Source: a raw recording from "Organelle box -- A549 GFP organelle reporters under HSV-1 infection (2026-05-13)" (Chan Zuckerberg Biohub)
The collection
Live A549 human lung adenocarcinoma cells, each well carrying one GFP-tagged organelle marker, were filmed uninfected or with mCherry-tagged herpes simplex virus 1 (MOI 3). For this marker there are 9 uninfected fields (well D5) and 16 infected fields (well C5). Fields of one well may overlap and are not independent replicates.

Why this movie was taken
It is one of the no-virus comparison fields; nobody chose it for what it shows, and it may be uneventful. Top left: GFP-tagged RAB11A, a recycling endosome marker (maximum projection, possibly not the cells' whole depth). Top right: label-free phase reconstructed from brightfield, one plane. Bottom left: the virus's mCherry channel, one plane; no virus was added here. Bottom right: Hoechst (DNA), one plane. Spinning-disk confocal, 0.352 µm per pixel. There are only 8 frames, at 0, 3, 6, 9, 12, 15, 18 and 21 h after virus was added to the infected wells, so cells can move, divide or detach unseen between frames. Contrast is fixed, with gamma 0.7 for fluorescence; the brightest parts can saturate. Bleaching, drift and focus are uncorrected.

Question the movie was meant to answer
Without virus, do the RAB11A signal, the cells and their nuclei change over 21 h, and if so how?

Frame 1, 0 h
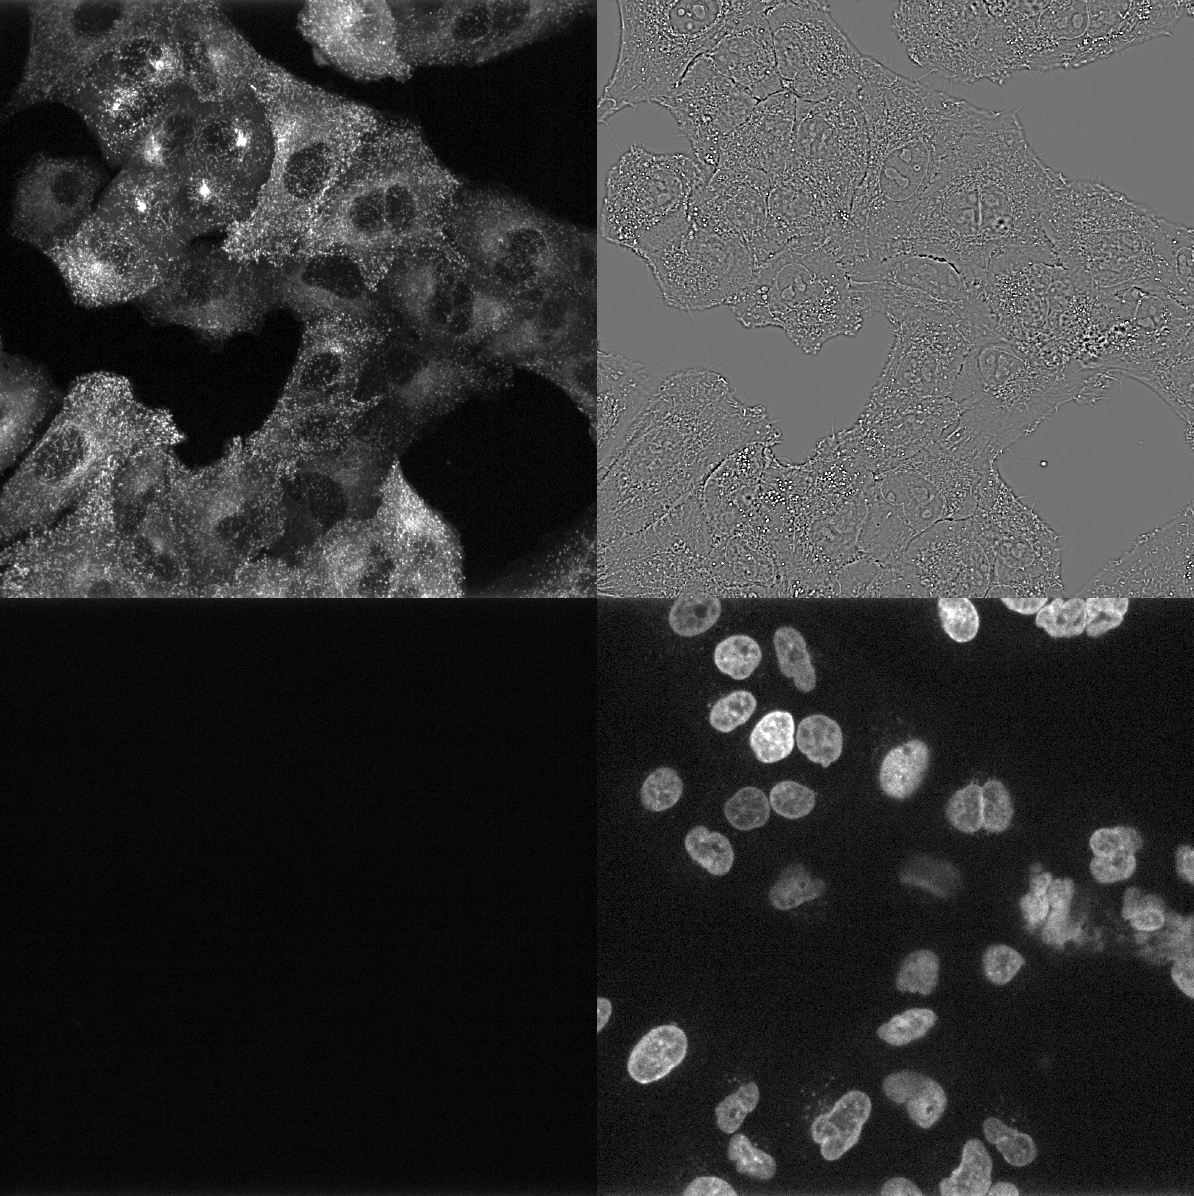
These A549 cells, a lung adenocarcinoma epithelial line, recycle membrane through endosomes carrying the GTPase RAB11A. In other cells, RAB11A vesicles gather around the centrosome, travel along microtubules, and use motors such as myosin V near the cortex to return internalised receptors and adhesion proteins to the surface. Herpesviruses are thought to draw on this traffic for envelopment and exit, so this field tests what RAB11A, cells and nuclei do over 21 h without virus.

At the start, the cells form spread, adherent islands with open substrate between them and ruffled or pointed free edges, so they have room to move and divide. GFP-RAB11A marks fine puncta throughout the cytoplasm and is excluded from nuclei. A group of neighbouring cells instead concentrates it in one compact juxtanuclear spot each, probably the pericentrosomal recycling compartment. Levels differ between cells, probably from unequal expression and cell thickness.

Most nuclei are smooth interphase ovals with textured chromatin and visible nucleoli; no condensed mitotic chromosomes are evident. One cell seems to hold two abutting nuclei, perhaps after failed cytokinesis. A few nuclei are lobed, and one crowded, granular patch has ragged, hazy Hoechst signal, suggesting damaged or overlapping cells. The mCherry channel is empty, as expected without virus.

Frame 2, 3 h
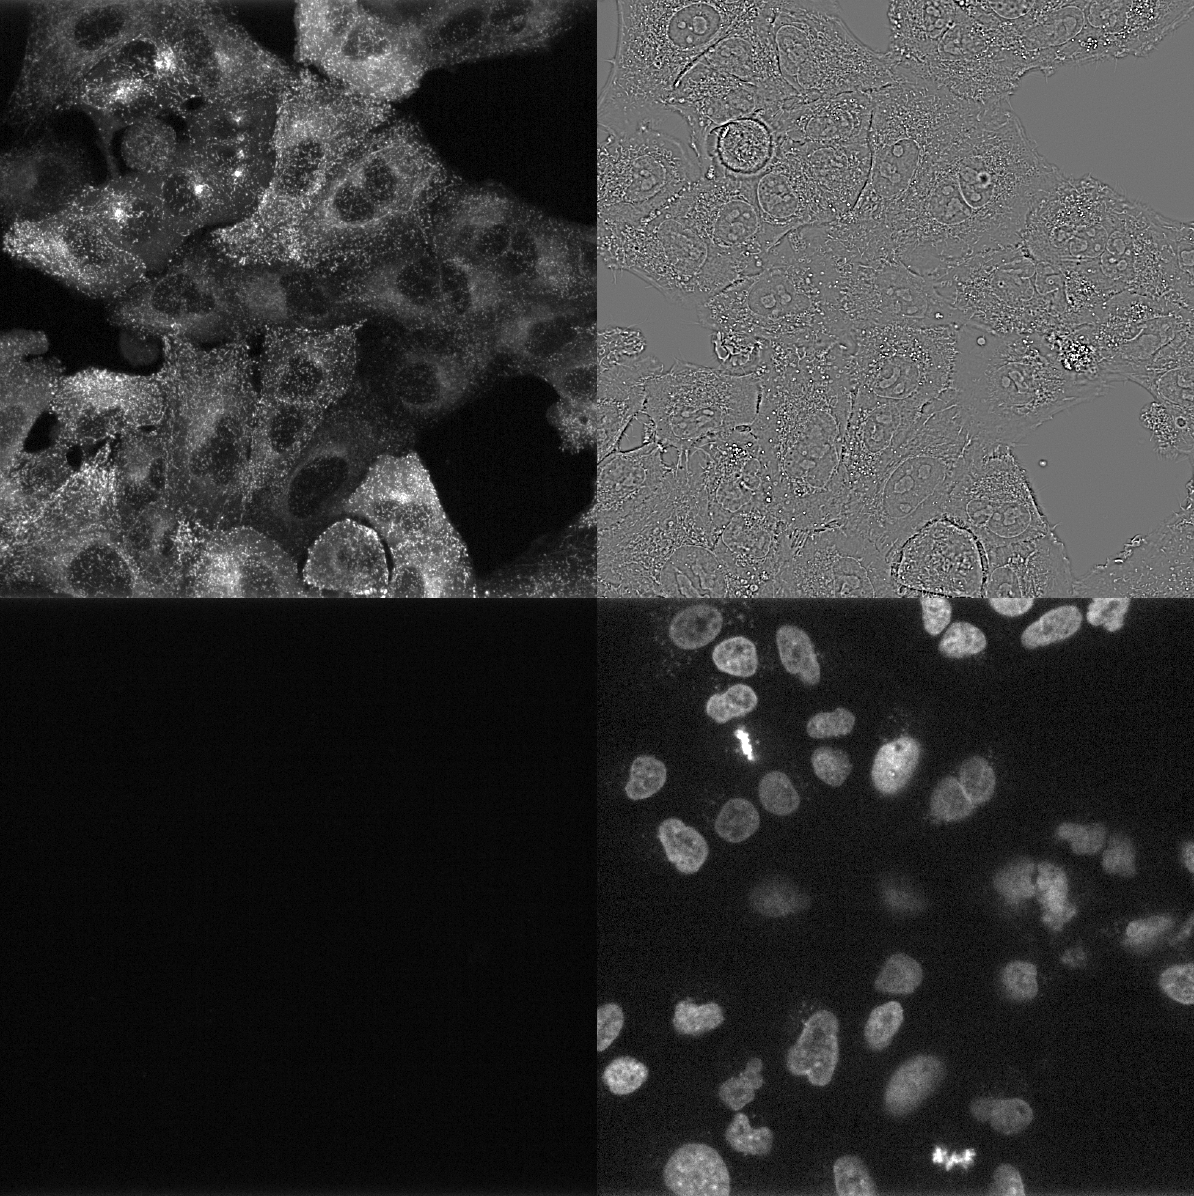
The uninfected cells are cycling: two are caught in mitosis and two more have probably divided unseen. In the group that had compact RAB11A spots, one cell has rounded up with its chromosomes in an edge-on metaphase plate. A larger rounded cell in the lower island holds condensed chromosomes in a crooked array, perhaps prometaphase or an abnormal spindle. The smaller mitotic cell shows diffuse, dim RAB11A and no compact spot, suggesting its recycling compartment dispersed, though rounding also redistributes signal. Beside it, two small nuclei lie where the neighbouring nucleus was, with a row of RAB11A puncta instead of one spot. In the lower island, a RAB11A-rich cell with one very large nucleus (about 320 µm²) has given way to two cells with nuclei half that size, parted by sharp new borders and small gaps. Nearby interphase cells keep their spots.

Cells of the upper and lower islands have meanwhile spread and migrated until they meet, closing most of the gap between them. The abutting nuclei remain paired in one cell, supporting binucleation. The ragged patch shows less hazy DNA but still contains dense debris. mCherry stays empty.

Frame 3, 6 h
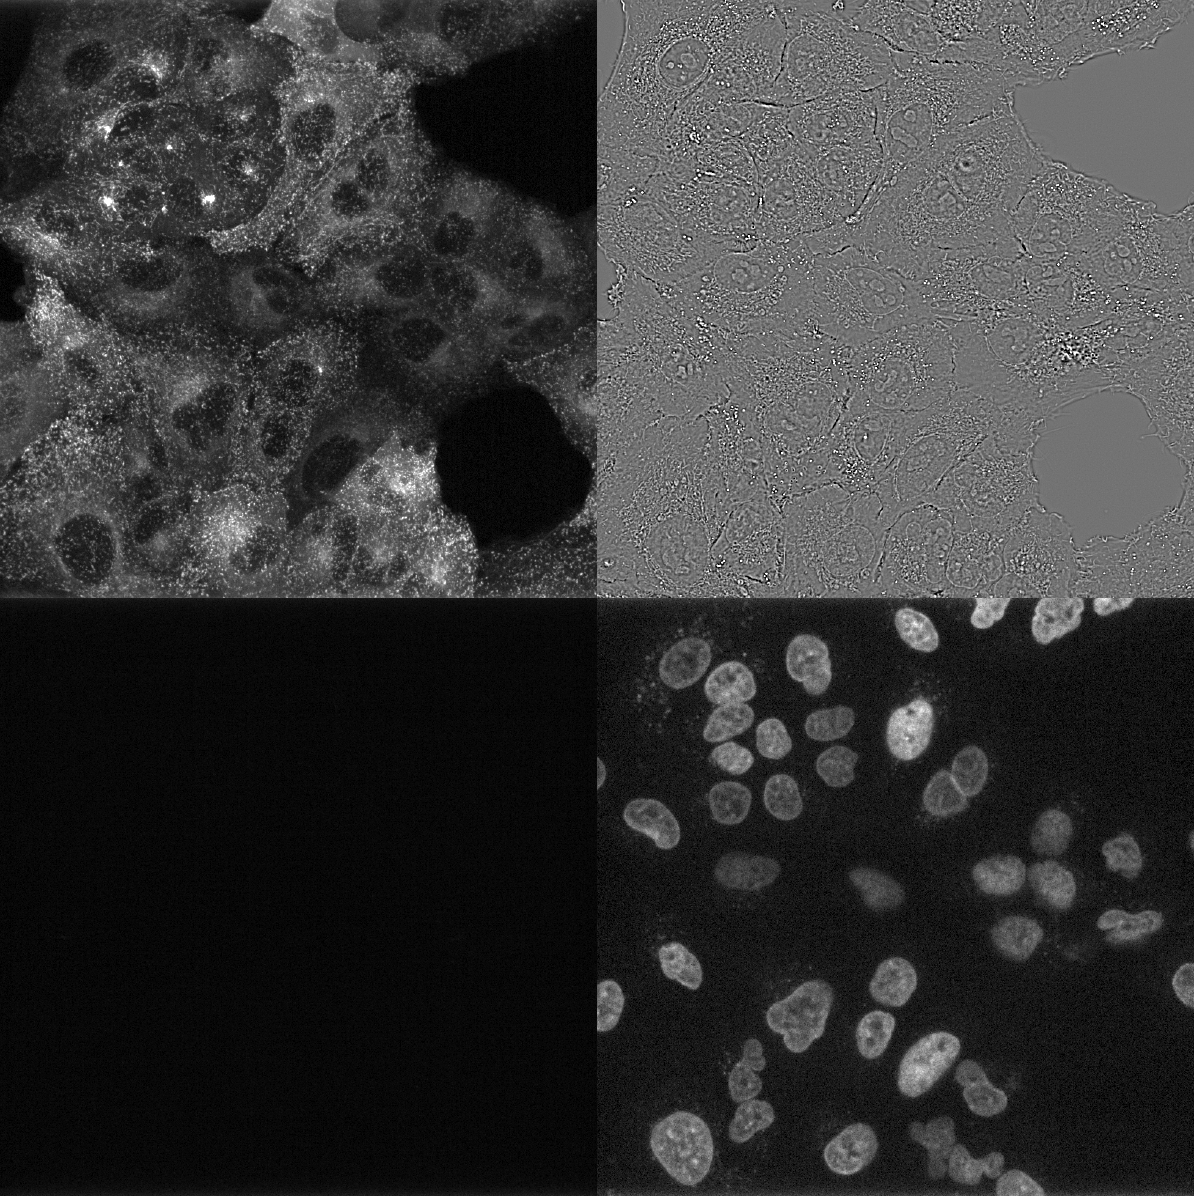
Both mitotic cells have exited division, with different outcomes. The metaphase cell in the compact-spot group has been replaced by two small, smooth interphase nuclei. Each has a small, bright RAB11A focus beside it, so the recycling compartment has probably regathered near each daughter's centrosome as interphase microtubules re-formed. The neighbouring pair, probably born before 3 h, has also replaced its row of puncta with clusters near its nuclei. The larger mitotic cell has flattened and left dim, multilobed nuclei in its place, which fits faulty chromosome segregation from its crooked array, though anaphase fell between frames.

The islands are now one sheet: cells have filled most of the gap at the left and joined around the lower-right gap, leaving a rounded hole. The abutting nuclei remain paired. Several ragged, hazy nuclei by the granular debris now appear as smooth ovals, so focus and overlap, more than damage, probably explain their earlier look. mCherry remains empty.

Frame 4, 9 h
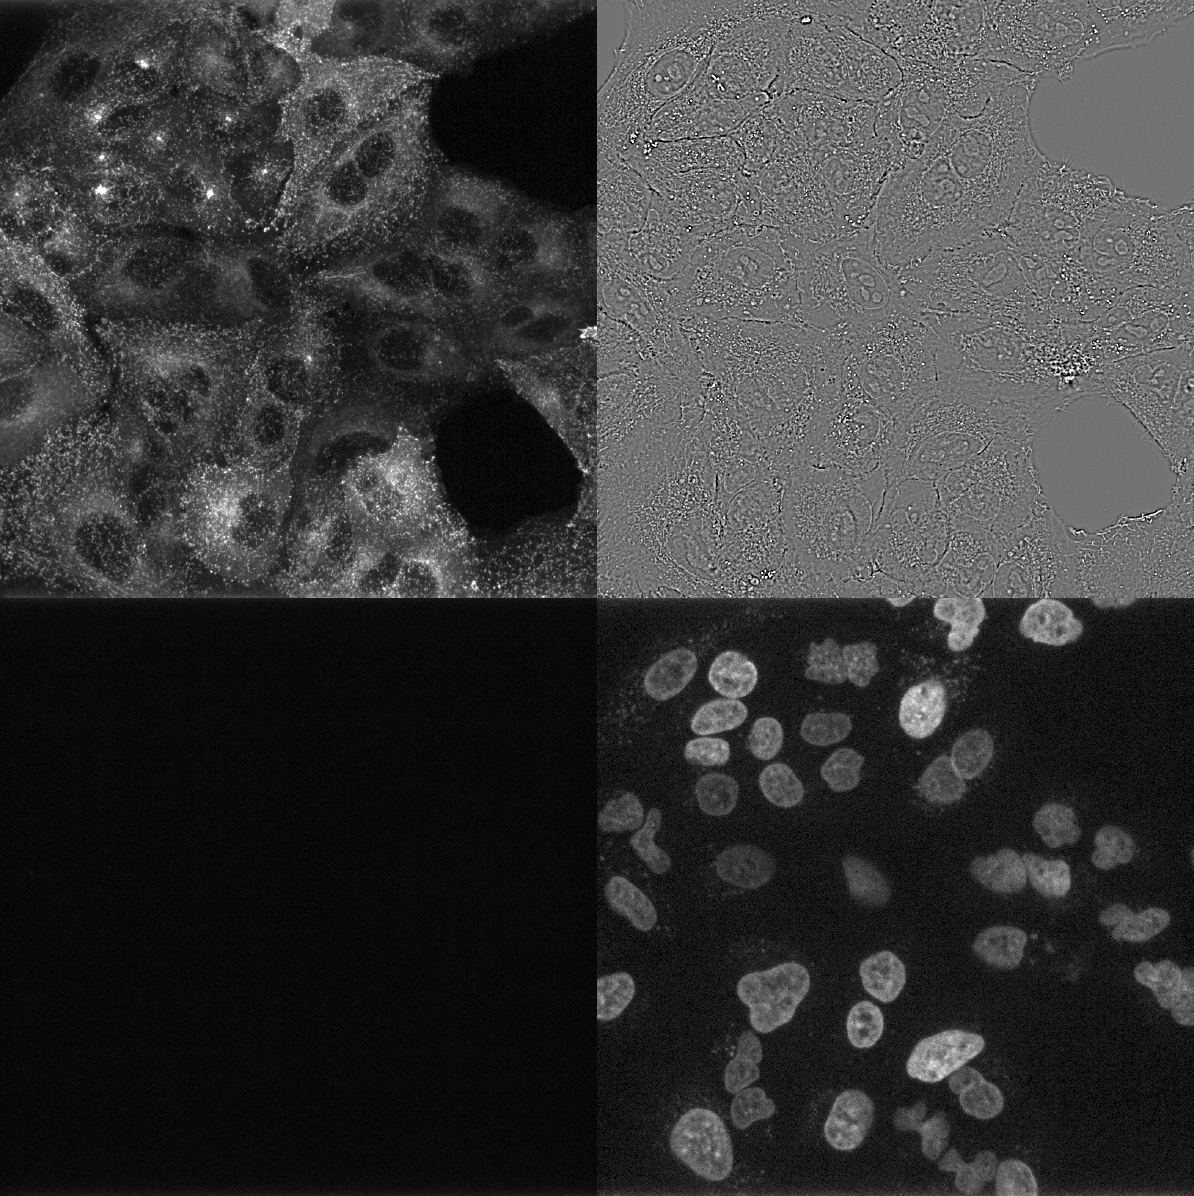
About two more divisions have fallen unseen in this interval. In the upper part of the sheet, one notched nucleus has given way to two abutting, crinkled nuclei with granular chromatin, an appearance that fits early G1 nuclei still expanding after mitosis. Phase shows no clear border between them, but each already has its own RAB11A cloud on its outer side and a seam of puncta runs between them, so cytokinesis is probably under way; an unfinished or failed division is not excluded. At the left edge, a RAB11A-rich cell with one bean-shaped nucleus has become two cells with dim, irregular nuclei, a sharp border between them and a RAB11A cluster in each.

In the compact-spot group, the earlier daughters have rounder, smoother nuclei, and most cells now hold RAB11A in one tight juxtanuclear focus. This supports regathering of the recycling compartment after division; the other cells keep mainly dispersed puncta. The dim multilobed nuclei left by the larger mitotic cell have not rounded up, so their defect outlasts mitotic exit.

Cells continue to migrate: RAB11A-rich cells have closed the left gap, while the lower-right hole has shrunk by about a sixth. The binucleate cell persists, no condensed mitotic figure is evident, and mCherry stays empty.

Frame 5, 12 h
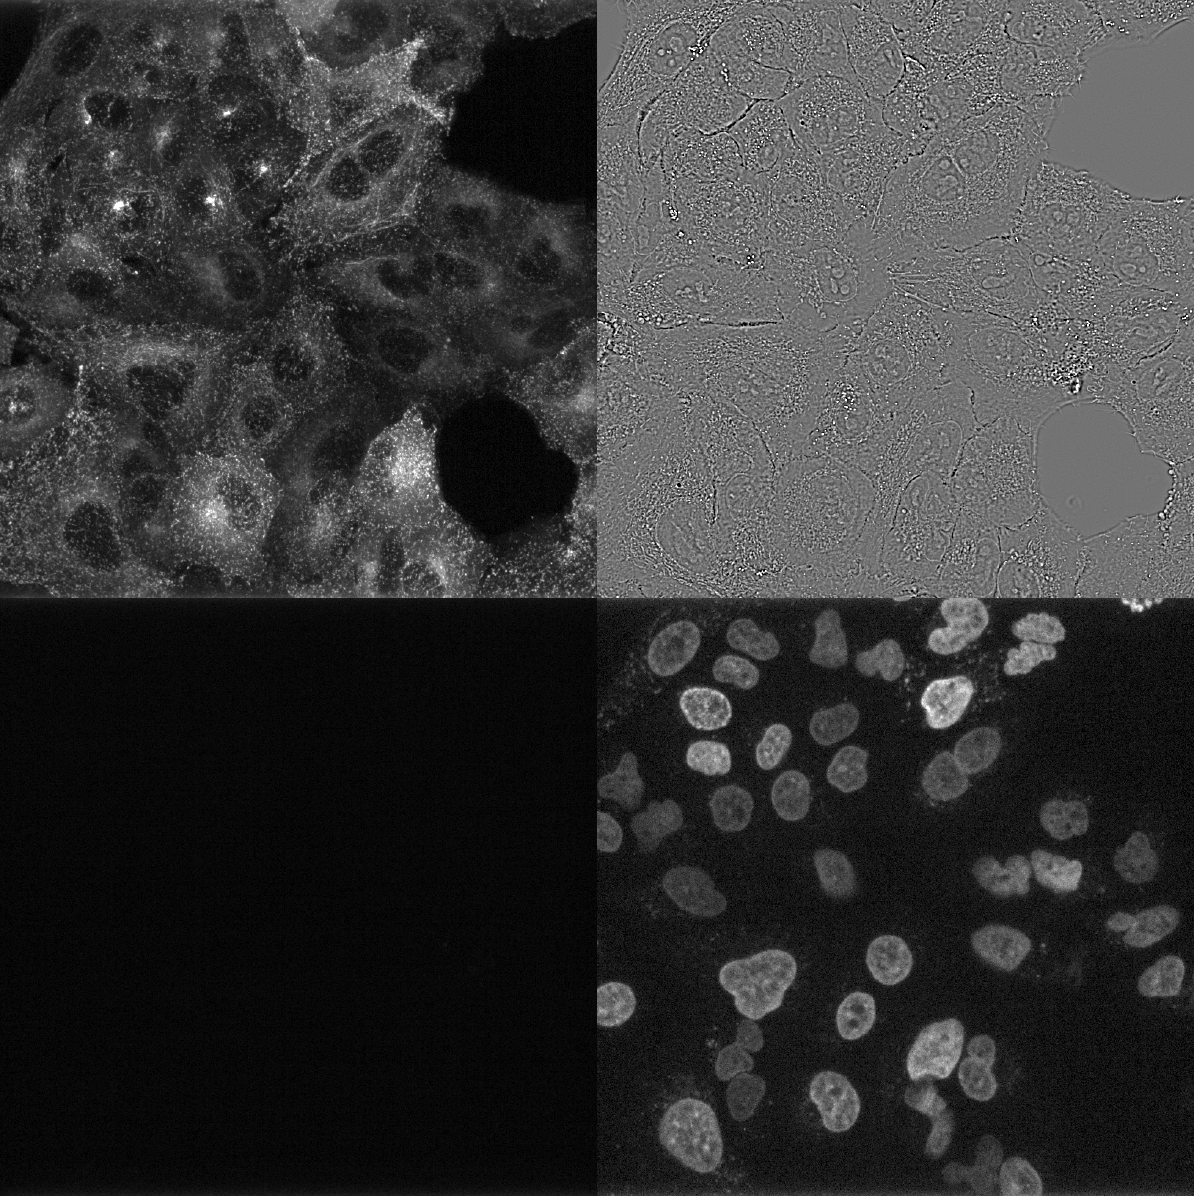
The sheet is still proliferating, with about two more divisions falling unseen in this interval. In the compact-spot group, a bright nucleus with coarse chromatin has given way to two small, dimmer nuclei just above its neighbours. At the upper-right margin, one oval nucleus has become two crinkled, tightly apposed nuclei, as expected for very recent daughters. Clumped, very bright DNA at the top edge could be another mitosis, but the cropped view cannot exclude a dying cell.

The crinkled pair seen at 9 h has separated and smoothed, with what looks like a cell border between them in phase. This supports normal division and argues against failed cytokinesis. By contrast, the binucleate cell keeps its paired nuclei.

RAB11A changes in single cells only. At the left edge, a cell that had a broad, diffuse RAB11A haze at 9 h has gathered bright puncta over its now round nucleus, so its recycling compartment has repositioned. The RAB11A-rich cell bordering the lower-right hole keeps its signal between nucleus and free edge, roughly where it lay at 6 h. Several compact juxtanuclear foci persist, while other cells hold dispersed puncta. The hole persists, and mCherry stays empty.

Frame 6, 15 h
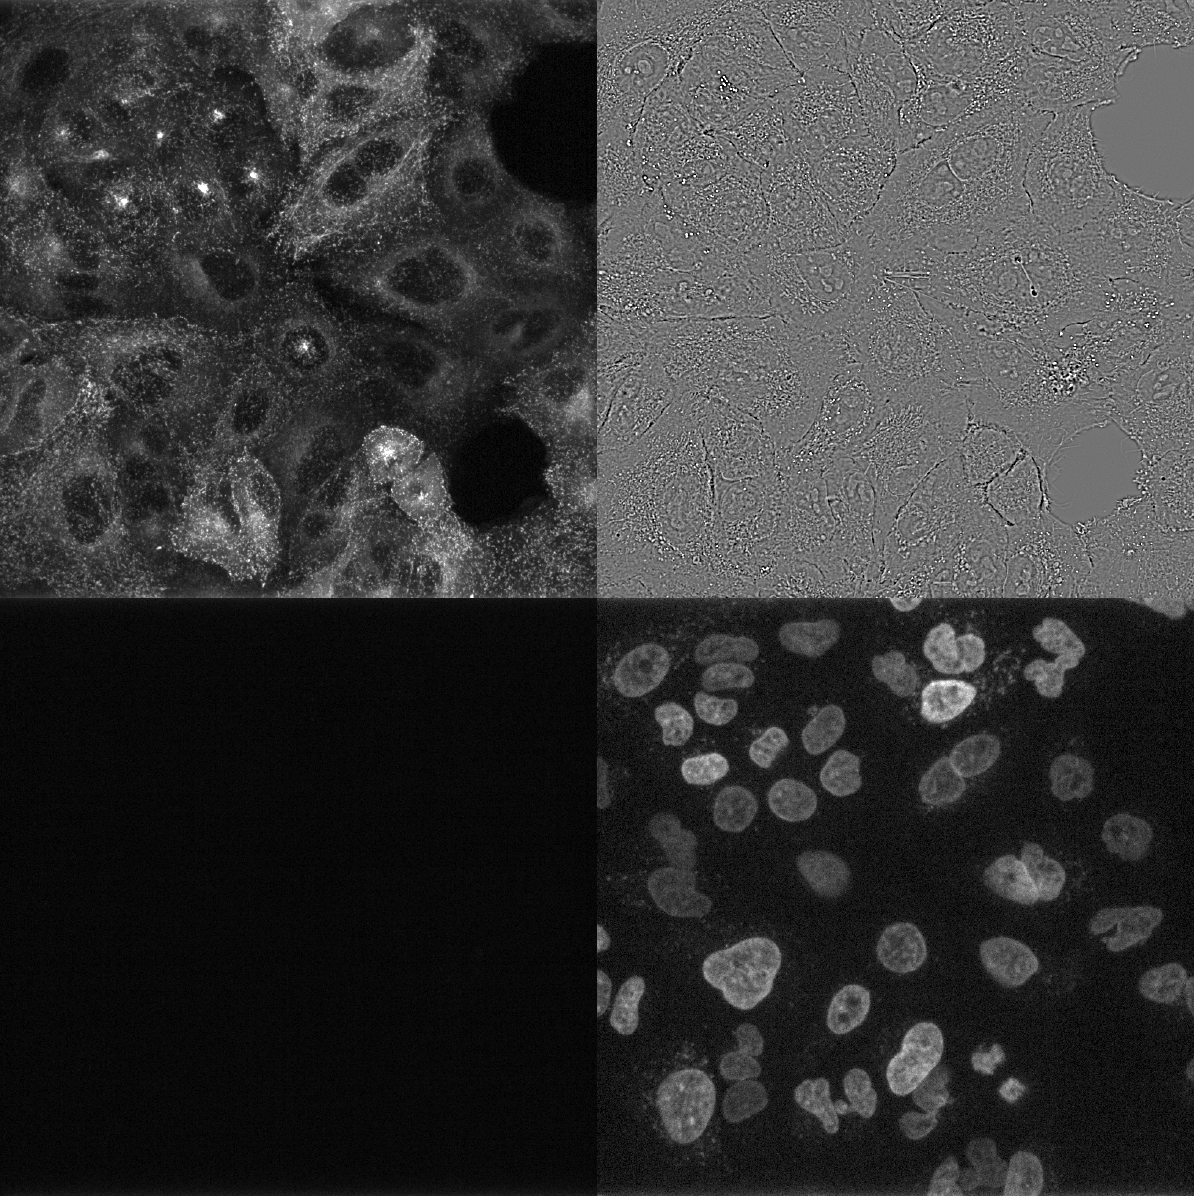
At least four cells divided in this interval. The RAB11A-rich cell beside the lower-right hole has become two rounded daughters with small, compact nuclei and a sharp phase border between them, so it was caught at or just after cytokinesis. Each daughter already holds RAB11A in a bright cluster, suggesting recycling endosomes regather before the nuclei fully expand.

Another RAB11A-rich cell, lower in the sheet, now has two crinkled nuclei with a small separate DNA body between them, probably a micronucleus from a lagging chromosome. The compact-spot group also has a new nuclear pair. The left-edge cell whose RAB11A gathered over its nucleus by 12 h has become two cells. A mid-sheet cell with scattered puncta at 12 h has now formed a similar cluster over a round nucleus, perhaps also before mitosis.

Two other mid-sheet cells have probably merged. At 12 h a border ran between and beyond their nuclei; now the nuclei abut inside one ring of RAB11A and granules, with a line confined between them, as in the binucleate cell. Overlap is not excluded.

The sheet has advanced into the upper-right gap, and the lower hole has lost over two-fifths of its area. The binucleate cell persists, and mCherry stays empty.

